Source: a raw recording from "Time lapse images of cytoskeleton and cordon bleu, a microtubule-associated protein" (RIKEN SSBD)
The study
The authors ask how microtubules affect condensate formation and actin assembly by the actin nucleator Cobl (cordon-bleu) at epithelial junctions, using cell recordings and assays with purified proteins.

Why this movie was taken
It is one of a cell-free TIRF set testing for filament severing: no Cobl, 100, 200 or 400 nM Cobl, and 400 nM Cobl plus microtubules. This is 200 nM without microtubules. Grey shows rabbit skeletal muscle actin filaments (20% Alexa Fluor 488-labelled), polymerized at 0.5 µM in the chamber for 15 min and washed. At about the start of recording the solution was replaced with purified full-length FLAG-tagged mouse Cobl, unlabelled and not visible; no actin monomer was added with it. Inactivated (NEM) myosin on the glass tethers filaments; 0.5% methylcellulose, room temperature. Single panel, 0.16 µm per pixel, field 82 µm; 91 frames, 10 s apart, 0 to 15 min. The paper describes 30 min of observation; whether this file is an excerpt or was thinned in time is unknown. It appears already background-subtracted, and is lightly smoothed with fixed contrast and no bleach or drift correction, so dimming may include bleaching. Brightness is not comparable between movies.

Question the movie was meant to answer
Are preformed actin filaments severed or otherwise changed over time in 200 nM Cobl, without microtubules?

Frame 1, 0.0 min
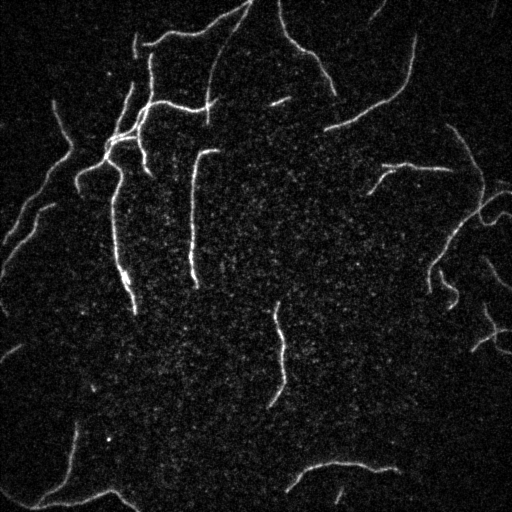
Actin filaments, built beforehand from muscle actin and tethered to the glass by inactive NEM-myosin, now face 200 nM unlabelled Cobl in a solution with no added monomer. Each filament is a polar double-stranded polymer whose ends normally exchange subunits with free actin. With the monomer washed away, loss should outpace addition, so filaments may shorten from their ends even without Cobl. Cobl carries WH2 domains that bind actin; in other biochemical work it nucleates filaments, sequesters monomers and severs. The test is where loss occurs: severing would open a gap within a filament and create two new ends, whereas depolymerization would move existing ends inward. The no-Cobl movie is needed to separate these.

At this moment the filaments are mostly long and continuous, many 10 to 25 µm, with a few pieces of about 3 µm that could have grown short or broken during washing. Several hold tight bends, one nearly a right angle, which for a polymer with a persistence length near 10 µm suggests myosin tethers pin them. Some cross or run side by side, and brighter stretches there probably reflect overlap rather than Cobl binding. Speckle between filaments may be adsorbed actin or noise. I see no clear internal gaps, so this is the baseline.

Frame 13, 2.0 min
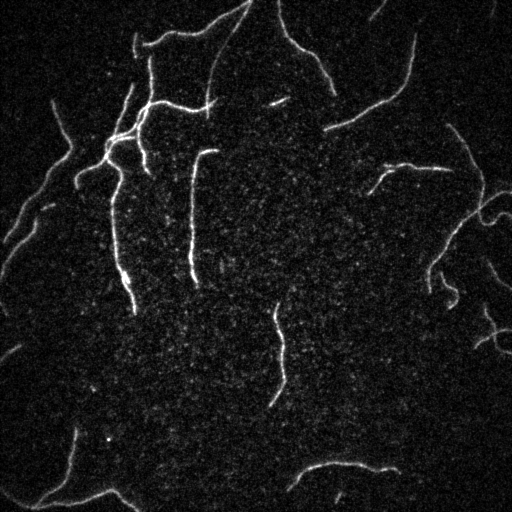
One filament has broken, while most of the visible loss is slow shortening from existing ends. At the left, a filament whose sharp kink was already thin has parted there: the gap is clear from about 0.7 min and reaches about 1.4 µm by 2 min, leaving a short piece beyond it. An internal gap with the flanks still in place is what severing predicts. Cobl might have cut there, but bending strain, light damage or part of the filament lifting from the glass could also explain it, and one event cannot decide.

Elsewhere several ends have withdrawn by roughly 0.3 to 0.9 µm, while other ends barely moved. That is about 1 to 3 subunits per second, no faster than the 5.8 reported for ADP-actin barbed ends in monomer-free buffer (PMC3181223), so Cobl is not needed to explain it. Most filaments remain unbroken and keep their bends, indicating that tethers hold and that 200 nM Cobl has not caused widespread fragmentation so far.

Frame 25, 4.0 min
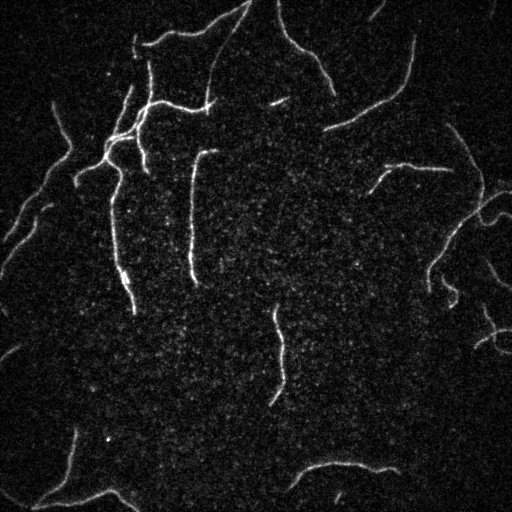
The filaments have begun to break at more sites while still losing actin slowly from their ends. The short arm of the sharply bent filament parts at about 3 min, roughly 1.3 µm from its tip and beyond the corner, leaving a narrow dark gap. The short upright filament above the tangled cluster splits near its middle at about 3.3 min. A thin spot in the long upper filament beside it deepens into a narrow gap by about 4 min. In all three the flanks stay in place, as severing predicts, but light damage or weak points left from assembly could do the same.

The upper end near the tangled cluster withdrew by about 0.8 µm, as did the hooked filament's upper end, and several others by 0.2 to 0.5 µm, roughly 1 to 3 subunits per second. Many ends did not measurably move. That unevenness could reflect polarity, since pointed ends of ADP-actin lose only a few tenths of a subunit per second. Tethers or Cobl holding some ends could look the same.

The earlier gap at the kink has stayed about the same width. Overall dimming may be bleaching.

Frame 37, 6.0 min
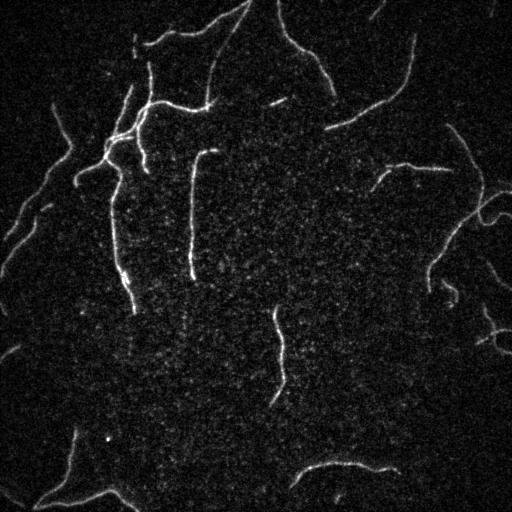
Cutting or fracture continues, with two more filaments parting while ends go on losing subunits. The tip of the small hooked filament at the right separates beyond its bend, with a gap of about 0.5 µm by 6 min. The short arm near the right-hand loop also parts from the rest of its filament just before the crossing, from about 5 to 6 min. The gaps that opened earlier in the sharply bent filament's short arm, the short upright filament and the long upper filament have each widened rather than closed. Progressive widening is what two new ends losing subunits would do, and makes lifting from the glass a poorer explanation.

The lower end of the sharply bent filament has withdrawn by about 1 µm, roughly 3 subunits per second, and the lower left end of the angled filament at the right by about 0.7 µm. The long filament below the tangled cluster has kept its lower end, so ends still differ, perhaps through polarity, tethering or bound Cobl. Most long filaments stay intact; whether Cobl is the cause needs the no-Cobl movie.

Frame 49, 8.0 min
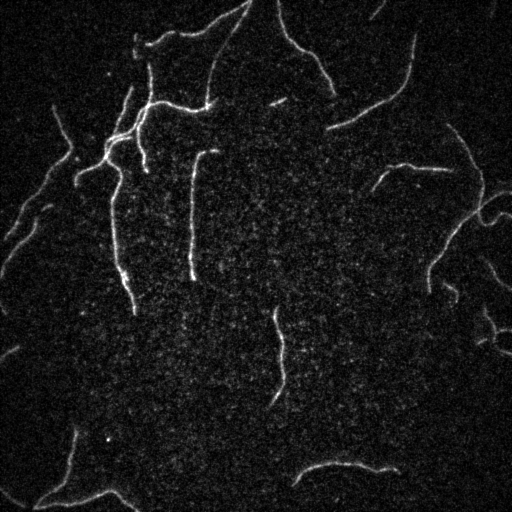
Most long filaments have barely shortened in these two minutes, and the clearest losses are in small pieces. The lower end of the sharply bent filament, which lost about 1 µm earlier, is now still. That suggests a pause, perhaps at a tether, a damaged subunit or bound Cobl; pauses also occur in filaments depolymerizing without Cobl (PMC3181223). The left end of the arched filament near the bottom withdrew by about 0.4 µm, within ordinary depolymerization rates.

A small piece below that arch has shrunk from about 1.8 µm to a dim remnant under 1 µm, mainly from its upper end. It has been shortening steadily since the start, so subunit loss explains it better than sudden detachment. The hooked filament's detached tip has almost gone.

The curved filament near the top right begins to part about 4 µm from its upper end, on a nearly straight stretch, with a narrow gap of about 0.5 µm by 8 min. The short arm beside the right-hand loop is now well separated from the crossing. So breaks are not confined to sharp bends, although most long filaments are still continuous.

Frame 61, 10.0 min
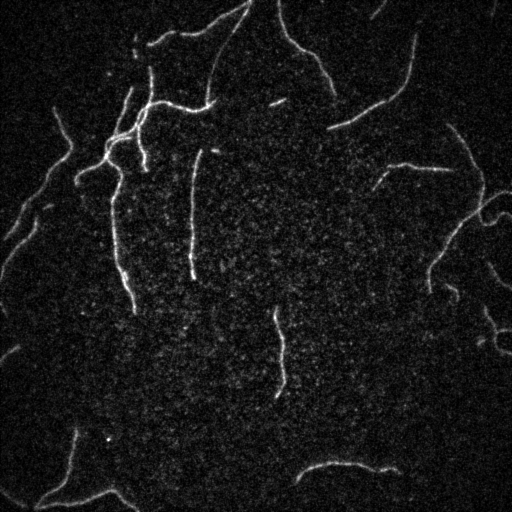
The arched filament near the bottom now breaks, and the sharply bent filament lets go of its bend. The arch parts from about 9.5 min at the dip near its right end, with a gap of about 0.8 µm by 10 min and both flanks in place. Cobl could have severed there, though strain or light damage remain possible. The angled filament at the right also shows a first narrow notch midway along its length, where it is only gently curved.

The sharply bent filament's arm was already cut. At about 9.5 min what remained of the arm beyond the corner swings up into line with the shaft, widening the gap to about 1.6 µm beside a stub about 1.3 µm long. Actin is stiff at this scale, so the cut end probably came free of a tether and the stored bend relaxed.

The central filament's lower end withdrew by roughly 1 µm, about 2 to 4 subunits per second, below published ADP-actin barbed-end loss, while its upper end hardly moved. That fits a polar filament with unequal ends. Most long filaments remain intact, so any severing is infrequent.

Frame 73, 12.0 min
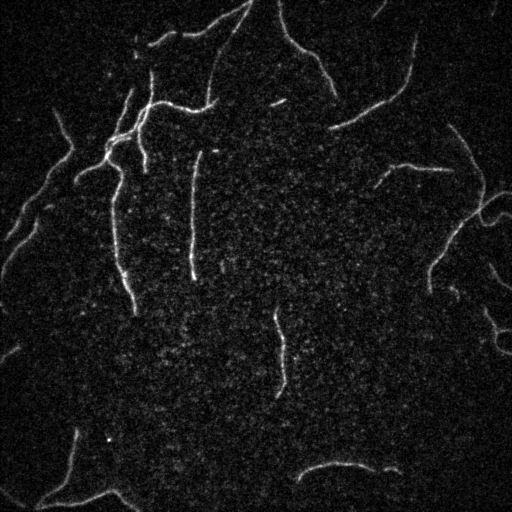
No clearly new break appears; the cuts already made are growing as their new ends lose subunits. The gap in the arched filament widens from about 0.8 to 1.6 µm, almost wholly because the small fragment retreats while the arch's own end holds. The gap in the curved filament near the top right grows from about 0.6 to 1 µm and is now dark across. The notch midway along the angled filament at the right resolves into two pieces. The long upper filament's gap widens slightly to just over 1 µm. Gaps that widen steadily with flanks in place are better explained by real cuts followed by end loss than by lifting from the glass. They lie on sharp bends, gentle curves and nearly straight stretches alike.

The central filament's lower end has almost stopped after its earlier withdrawal, probably pausing at a tether, a damaged subunit or bound Cobl. The hooked remnant and the fragment by the right-hand loop keep shrinking. Most long filaments remain intact, so breakage is still infrequent; the no-Cobl movie must show whether it exceeds background.

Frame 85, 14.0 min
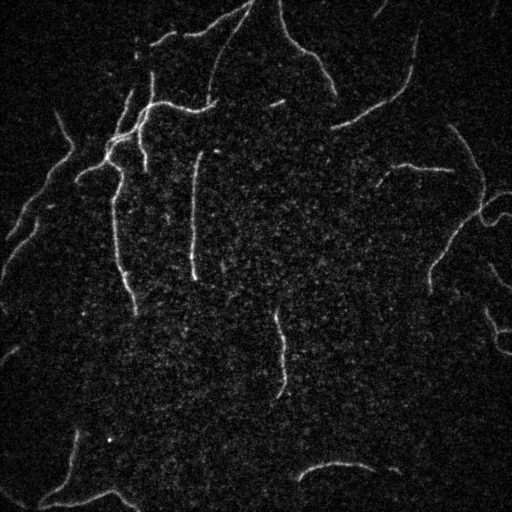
Fragmentation has nearly paused, with one possible new break and otherwise slow loss from existing ends. The curved filament near the top right has a second thin spot lower down, where the signal falls to about a third of its neighbours; this is provisional. The angled filament at the right, a separate filament lying beside its horizontal neighbour, is now clearly in two pieces with a gap of about 0.6 µm, and its pieces are shrinking.

The break in the arched filament is informative: its gap widened to roughly 2.4 µm, mostly because the small fragment retreated by about 0.7 µm (2 subunits per second) while the arch's own end stayed almost put. A cut creates one barbed and one pointed end, so unequal loss is expected, though a tether could also hold the arch's end. The gap in the long upper filament barely widened. The hooked remnant is down to a faint piece about 2 µm long.

The central filament's lower end remains stalled, and most long filaments are intact. At 200 nM Cobl, any severing is therefore infrequent, and attributing it to Cobl needs the no-Cobl movie.

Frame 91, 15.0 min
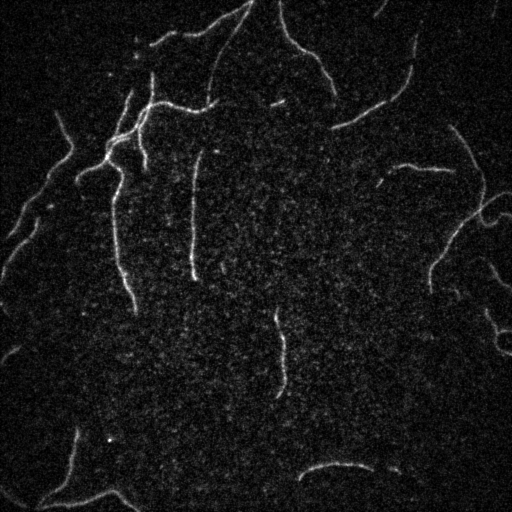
The fragments keep losing actin in the last minute, and one further break is probable. The thin spot low on the curved filament near the top right has deepened into a narrow gap of about 0.7 µm, while that filament's upper gap has reached about 1.6 µm. The two pieces of the angled filament at the right have drawn apart to about 0.9 µm, and the piece nearer the horizontal filament is now little more than a dot.

The gap in the long upper filament holds at about 1.2 µm. It has never closed again, which favours a true break over a filament lifting from the glass and returning. The arch and its fragment are now about 2.6 µm apart, while the central filament's lower end stays stalled.

After 15 min in 200 nM Cobl, most filament length survives, with slow, uneven end loss and sparse breaks that add up: about nine clear internal gaps, none of which has healed. Modest severing fits this best, but Cobl is invisible here, and only comparison with the no-Cobl movie can separate it from strain and light damage.

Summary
Preformed actin filaments, tethered to glass by inactive myosin, slowly lost subunits from their ends over 15 min in 200 nM Cobl and broke internally at scattered sites. Without added monomer, loss should exceed addition. At 0 min most filaments were long and continuous. Ends then withdrew unevenly: the arched filament's left end lost about 2.5 µm by 15 min, averaging about 1 subunit per second, while others barely moved. The central filament's lower end withdrew about 2 µm in all, half of it between 8 and 10 min, then stalled.

Breaks accumulated throughout. A filament parted at its kink by 0.7 min, the sharply bent filament's short arm at about 3 min, the short upright filament and the long upper filament between 3 and 4 min, the hooked filament's tip and the arm by the right-hand loop between 5 and 6 min, the curved filament at the top right from about 7 min, and the arch and the angled filament near 10 min. These gaps persisted and generally widened. Small pieces shrank, mostly by end loss. Most filament length survived.

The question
Yes, preformed filaments change in 200 nM Cobl: they shorten from their ends, and about nine break internally within 15 min. Comparing 8 with 12 min shows the arch parting with its flanks in place; 2 and 4 min show the bent filament's arm. This fits infrequent severing, well short of widespread fragmentation. Cobl is invisible, so the cause rests on the sister movies. Without Cobl, I saw end loss at a similar pace (one filament lost about 3 µm) but no comparable gap with flanks held; those filaments move more, so a cut piece might drift off unnoticed. At 100 nM there were few new gaps if any. At 400 nM there were a dozen or more, several on single filaments; with 400 nM plus microtubules I saw few if any. That supports dose-dependent severing by Cobl, but each condition is one field, and differences in tethering or light dose are not excluded.

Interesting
1. Breaks are not confined to bends. Local curvature at nine break sites ran from below average to near the top of the range, only weakly higher than along the filaments overall, and the tightest bends did not break. Cobl may cut almost anywhere, with at most mild help from strain. Confidence is moderate: events are few. Test by mapping breaks against curvature at several Cobl doses, varying tether density and light dose.

2. Gaps often widen from one side only: the arch's own end and one flank of the long upper filament stay put while the opposite end recedes. A cut exposes one barbed and one pointed end, which should lose subunits unequally; a tether or bound Cobl could also hold one side. Ends also stall, as at the central filament's lower end by 12 min, and most loss is below the 5.8 subunits per second reported for ADP-actin barbed ends (PMC3181223), where pauses also occur without Cobl. I am sure of the asymmetry, unsure of the cause. Test with polarity-marked filaments and labelled Cobl.

3. The bright patch low on the long filament below the tangled cluster fades faster than the filament on either side, from over twice to about 1.4 times its neighbours by 15 min, while the filament persists. A short overlapping filament has probably depolymerized or detached; bleaching alone should dim both alike. Confidence is moderate. Test with two-colour filaments.

